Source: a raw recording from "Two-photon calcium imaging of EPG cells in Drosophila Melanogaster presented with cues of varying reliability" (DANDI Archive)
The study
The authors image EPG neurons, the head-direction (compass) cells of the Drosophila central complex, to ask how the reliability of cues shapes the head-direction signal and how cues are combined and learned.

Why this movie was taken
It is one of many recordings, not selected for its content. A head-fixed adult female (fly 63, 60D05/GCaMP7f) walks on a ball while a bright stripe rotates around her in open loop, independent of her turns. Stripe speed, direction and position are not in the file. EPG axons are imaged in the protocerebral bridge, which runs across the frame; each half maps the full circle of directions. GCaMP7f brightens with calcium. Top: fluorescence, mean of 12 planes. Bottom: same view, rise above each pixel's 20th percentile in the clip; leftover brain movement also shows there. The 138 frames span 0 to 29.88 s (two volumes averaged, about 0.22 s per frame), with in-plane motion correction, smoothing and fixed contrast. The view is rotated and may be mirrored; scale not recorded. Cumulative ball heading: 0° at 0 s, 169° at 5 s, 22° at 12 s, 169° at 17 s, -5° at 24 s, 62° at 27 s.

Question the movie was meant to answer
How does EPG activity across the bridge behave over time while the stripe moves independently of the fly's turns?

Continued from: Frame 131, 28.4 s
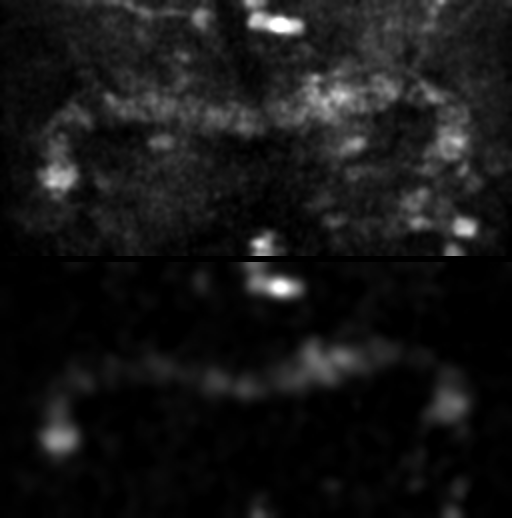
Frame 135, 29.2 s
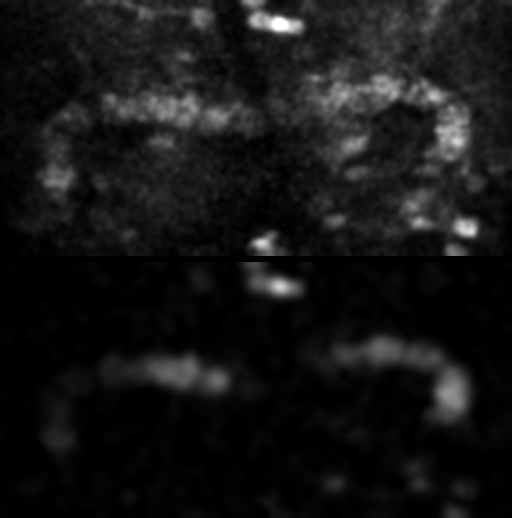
The compass bump gives up the seam heading and re-forms, still broadly, at the heading it took after each earlier seam exit, but by a partly different route. The patch beside the midline moves outward through its half's arch from 28.6 to 29.0 s instead of only fading in place. In the other half, faint calcium fills the arch and middle, then concentrates in the inner-middle glomeruli as the outer tip fades. Those steps run against the usual rotation. The outer bend, already active on the forward side, also strengthens, mostly after 28.8 s. At the 17.0 s exit the same arch lit less than half as strongly, so the difference is one of degree.

The bump is therefore probably being drawn toward a distant heading from both sides at once, with the backward broadening at 28.4 s as its start. A backward turn through PEN neurons, alongside stripe input at the new heading, could explain the mixture, but the ball's heading is not recorded here.

This stage comes about 11.8 s after the matching stage of the last exit, again favouring periodic stripe input. The off-bridge spot near the midline starts dimming, consistent with a tuned EPG neuron.

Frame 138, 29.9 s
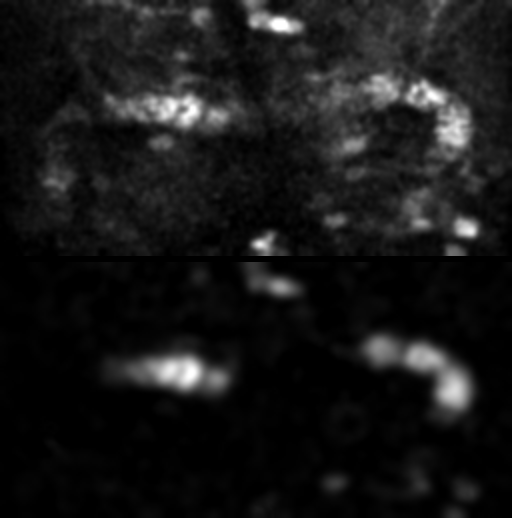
The compass bump resolves into one strong, still broad heading, as EPG activity drawn from both sides of the ring merges. EPG axons in the middle of one half more than double their GCaMP7f signal in place, while the outer bend and especially the arch beside it brighten in the other. The old outer tip goes quiet by about 29.4 s and the innermost arch by 29.7 s. Both copies strengthen together while the flanks clear, as expected if recurrent excitation reinforces the winner and broad inhibition silences competitors; calcium decay probably contributes to the fading. The off-bridge spot near the midline keeps dimming, as a neurite tuned to the seam heading would.

This is the third arrival here, after intervals of about 10.7 and 11.6 s, despite a partly backward route. Reaching the same heading nearly on schedule favours a periodic stripe anchoring the bump, with self-motion perhaps altering its path and timing. Without stripe positions, and with no ball heading after 27 s, this remains an inference.

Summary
EPG neurons hold the fly's heading as one calcium bump on a ring, displayed twice in the protocerebral bridge. From other work, recurrent excitation and broad inhibition sustain it, ring neurons supply visual cues and PEN neurons supply turning signals (PMC5440168, PMC10353971).

The two copies appeared at 0 s at one outer end and beside the opposite midline, then broadened across the map's seam by 3.9 s. From 5.2 to 7.6 s the bump moved to the middle of one half and the outer bend of the other. It crept onward, shifted fast from 10.3 to 11.3 s, and returned near its starting heading. After a hold it left again at 16.8 s, drifted, shifted fast from 21.4 s, and completed a second circuit by about 24.4 s. At 28.4 s it flattened, and by 29.9 s it had re-formed at the post-seam heading, drawn from both sides. Activity usually rose ahead before fading behind, with GCaMP7f decay probably contributing to the overlap.

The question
The movie answers partly. It shows clearly that EPG activity usually forms one bump, copied in both halves, that circles mainly one way with pauses, creeps and fast shifts. Frames at 0 and 24.4 s show nearly the same heading, as do 17.9 and 29.9 s; 10.3 s shows the broadened state between headings.

The bridge pattern repeats best after 11.6 s, with single passes 10.6 to 12 s apart. The ball swings back and forth (169° at 5 s, 22° at 12 s, 169° at 17 s, -5° at 24 s), with almost no net turn over two bump circuits, and reads 38° at both 21 and 22 s as a fast shift gets under way. Periodic stripe input therefore probably dominates. In another recording of this fly, with the ball nearly still for over 20 s, the bump circled the same way about every 1.9 s, so vision can carry it without turning. Stripe-following remains unproven without stripe positions. The ball's swings also repeat about every 12 s, in step with the bump, so a smaller self-motion contribution cannot be separated here.

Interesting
1. The bump dwells at two headings, near the seam and at the middle and outer bend, and moves quickly between them (for example 10.3–11.3, 16.8–17.7 s). The same two-step pattern appears in this fly when the ball is still, so turning is not needed. Some stripe positions may drive ring neurons more strongly, recurrent excitation may hold the bump, or unevenly labelled glomeruli may exaggerate the steps. The pattern is fairly certain, the cause is not. Align bump phase to stripe position, at several constant speeds and in darkness.

2. The last exit looks unlike a simple rotation: activity drains backward on one side while the bend rises ahead (28.4–29.2 s). The arch also lit at the 17.0 s exit, less than half as strongly. Conflicting cues might make the ring replace one heading with another. I am moderately confident; volume averaging could blur a fast shift. Image faster, with imposed stripe jumps, and reduce Δ7 output to test inhibition's role.

3. One outer end lights up over a second after activity crosses the midline (before 15.3 s; again 24.4–26.2 s), but not at the first pass, near 2.6 s. A fixed difference in labelling or calcium threshold therefore explains it poorly alone; drive to the linked copies may differ. I am moderately confident in the lag. Compare flies, normalise each glomerulus, and image ellipsoid-body wedges simultaneously.

